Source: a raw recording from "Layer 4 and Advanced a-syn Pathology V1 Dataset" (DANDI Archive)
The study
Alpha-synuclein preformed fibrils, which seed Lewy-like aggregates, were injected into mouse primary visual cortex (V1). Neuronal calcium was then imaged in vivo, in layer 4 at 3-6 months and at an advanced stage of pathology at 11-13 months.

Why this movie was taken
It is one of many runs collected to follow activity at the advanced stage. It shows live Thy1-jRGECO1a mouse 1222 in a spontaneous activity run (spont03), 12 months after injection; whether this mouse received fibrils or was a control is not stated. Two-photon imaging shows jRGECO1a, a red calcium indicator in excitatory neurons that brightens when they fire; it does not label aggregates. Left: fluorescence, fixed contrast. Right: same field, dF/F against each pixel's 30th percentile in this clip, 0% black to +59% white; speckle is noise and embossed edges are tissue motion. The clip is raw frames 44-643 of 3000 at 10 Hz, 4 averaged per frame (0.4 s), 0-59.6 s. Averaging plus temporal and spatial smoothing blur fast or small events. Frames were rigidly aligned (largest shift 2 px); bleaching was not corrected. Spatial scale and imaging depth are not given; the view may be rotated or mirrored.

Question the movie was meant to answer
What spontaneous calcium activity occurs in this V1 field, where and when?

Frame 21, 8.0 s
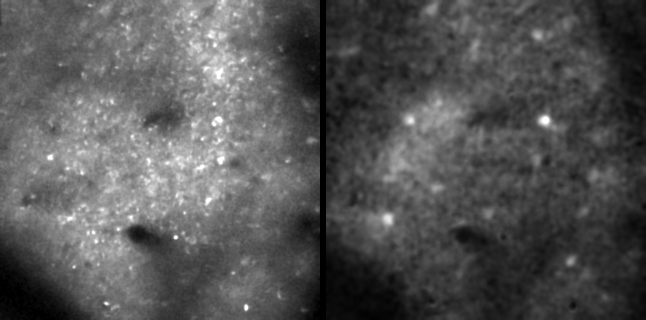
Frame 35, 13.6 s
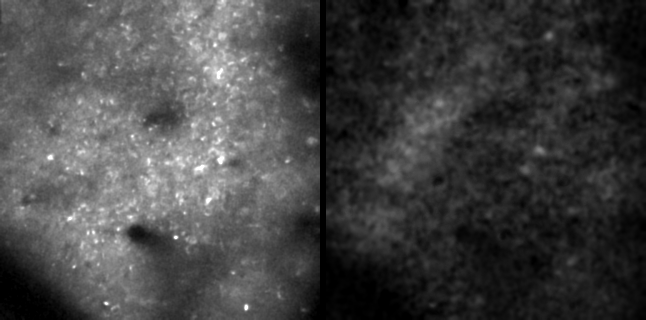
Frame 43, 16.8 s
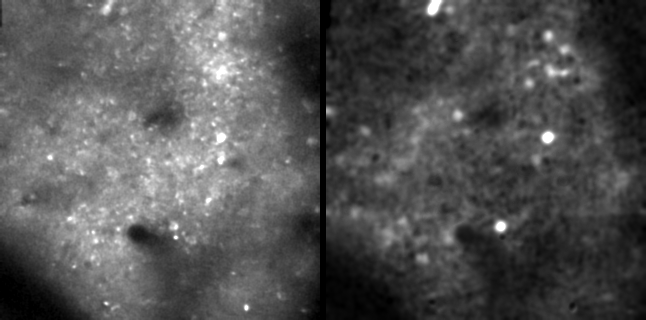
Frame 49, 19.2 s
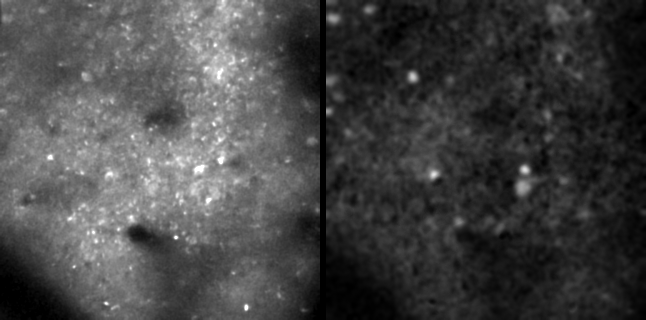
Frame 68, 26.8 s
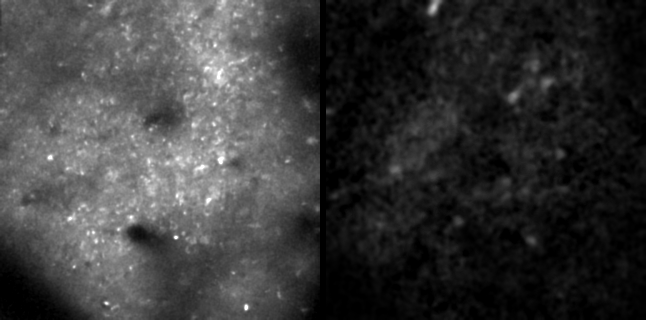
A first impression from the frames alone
Two neurons may switch between long low-calcium and high-calcium states. Seen: both sites appear as dark, soma-sized discs in dF/F between bright episodes. The first is bright at 0.0 s, dark at 4.8-10.0 s, bright at 15.2 and 17.6-18.8 s, dark at 28.8-34.4 s, and bright at 42.0 and 49.6-50.8 s. The farther-right site is dark in many frames from 3.2 to 15.2 s, bright at 20.4 s, dark at 23.6-30.4 s, and bright at 47.6 and 52.4-54.4 s. The early dark discs matter because the slow field-wide decline should push early pixels above reference. Inference: each cell's 30th-percentile reference is raised because its calcium is high for much of the clip, so the dark discs are pauses lasting several to over ten seconds. That differs from ordinary sparse bursting and would suit tonic firing, intrinsic bistability or slow calcium handling. A nearby dark spot beside a stable raw grain shows that displacement can make similar discs.

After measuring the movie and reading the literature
Fading and brief bursts explain dark cells
Two nerve cells that seemed to flip between long dim and bright states mostly show brief bursts, and their dark look can be explained by the surroundings fading more than they do together with a reference level raised by those bursts.

Untested first: the full 3000 frames and any comparison of fibril with control mice could not be run, and the multimodality test is weak for small steps hidden under bursts (5 of 20 found at 50 units, 1 of 20 at 30).

Seen: both named cells (2 of 2) appear as dark discs between bright episodes. N1 reaches 14 points and N2 12 points below the surround in the first 15 s. In the sampled early dark frames, however, raw fluorescence is above each cell's own reference; the surround is simply further above its own. Later dark frames at 23.6, 28.8 and 34.4 s are real lows, 2-6% below reference.

Two ingredients account for the discs. First, the field fades by 26%, and sites that fade less than their surroundings look dark early: across 40 active sites, dark time follows this difference (rho 0.64). Imposing the same fade on the surround in five steadier movies creates early dark contrast in 137 of 200 active sites and 188 of 200 static bright sites, against 3 and 1 before. Second, activity raises the reference, as the first reader proposed: 10 of 40 active but only 1 of 40 static sites are dark in this movie's panel. Fading alone is therefore not enough. Simulated brief bursts plus fading reproduce the discs.

The further claim, that this differs from ordinary sparse bursting, is not supported. At half-height the longest high period is 3.2 s in N1 and 2.8 s in N2, similar to two other active cells (2.4 and 4.0 s). A low threshold weakens this for N1, which then stays high for up to 11.2 s. Neither cell's amplitudes are significantly multimodal in 6 of 6 versions, two of them near the limit at p 0.07. The same test finds large pure two-state signals in 20 of 20 traces. A strong two-state pattern is thus unlikely, while a weak step in N1 stays open. N1's late activity is also compatible with clustering of bursts.

Sideways motion is small (within 0.3 px), though N1's ratio correlates 0.47 with shift size. Axial drift cannot be tested. The cause of the fade is unknown.

The clip's processing could have produced most of the dark appearance: a fixed percentile reference, no bleaching correction, a one-minute excerpt. Nearest opened paper: PMC5823956, on false negative signals from surround contamination. Fibril-seeding work removes slow drifts before analysis (PMC8643497). No source paper was found. Nothing new remains, and no link to synuclein can be drawn from two cells in one mouse of unknown treatment.

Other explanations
A. High-amplitude two-state switching in both cells (about 4%). Against: high periods at half-height last at most 3.2 s. Amplitudes not significantly multimodal in 6 of 6 trace versions (p 0.07-0.62; two at 0.07). The test finds pure two-state traces in 20 of 20, and 17 of 20 when bursts are added at 100 units.
B. A weak two-level shift under the bursts, mainly N1 (about 10%). Not excluded: with bursts the test finds only 5 of 20 at 50 units, 1 of 20 at 30, and gives 3 of 20 false positives on bursts alone. For: N1 stays above a quarter of its height for 11.2 s and is busier after 40 s. Against: N1 fades less than its ring (+7.0), which lifts its late ratio anyway.
C. Clustering of ordinary bursts over 10-20 s (about 50%, compatible with the main explanation). For: N1 quieter 1-11 s, active 40-55 s. Too few events for a test.
D. Lateral displacement (under 5%). Shifts within 0.3 px, correlation with dy and dx at most 0.10. Against dismissing it wholly: N1's ratio correlates 0.47 with shift size and 0.38 and 0.47 with two grains.
E. Axial drift contributing to the uneven fade (about 15%). Template correlation at least 0.95; not testable in one plane.

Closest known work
PMC5823956 (opened in passages) is nearest: neuropil subtraction can make false negative transients when the surround signal is large. Same family of artefact; here it comes from a fixed percentile on a fading field, without subtraction. 
PMC6181368 (opened in passages): Thy1-jRGECO1a mice, half-decay 110-180 ms after visual responses; no two-state cells in those passages. 
PMC8643497 (opened in passages): spontaneous cortical activity after striatal fibril seeding, with sliding 8th percentile removal of slow fluctuations; different indicator and injection site. 
PMC11957252 (abstract only): bleaching and dF/F in photometry. 
PMC10527161 (abstract only): modelled bistable firing transition; conceptual relative. 
Nothing is left as new.

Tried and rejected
Not run: the test on all 3000 raw frames, and fibril versus control (raw files and treatment not available). 
Alignment to rec_16238608 failed, so its N1/N2 numbers were discarded. 
The first automatic static-grain search gave 0-3% dark time in 12 of 12 grains; a wider one gave 1 of 40 dark in the panel and 8 of 40 dark over 20% of the time in the recomputed contrast, against 16 of 40 active. This speaks against fading as the sole cause. 
Own-trend detrending can absorb a slow state (active sites dark over 20%: 16 to 2; static: 8 to 0), so it is not decisive. 
Earlier wording that flashes last at most 2.8 s, and that grains make holes as deep as the cells, was too strong: dwell depends on threshold; recomputed means are deeper than the cells in 2 of 3 grains, but in the panel mostly shallower. 
Could processing have made it? Yes, in large part: a clip-wide 30th percentile on an uncorrected fade makes the discs. The 4-frame averaging and 1-2-1 smoothing lengthen events; a 60 s excerpt of 300 s cannot show long dwell times well.

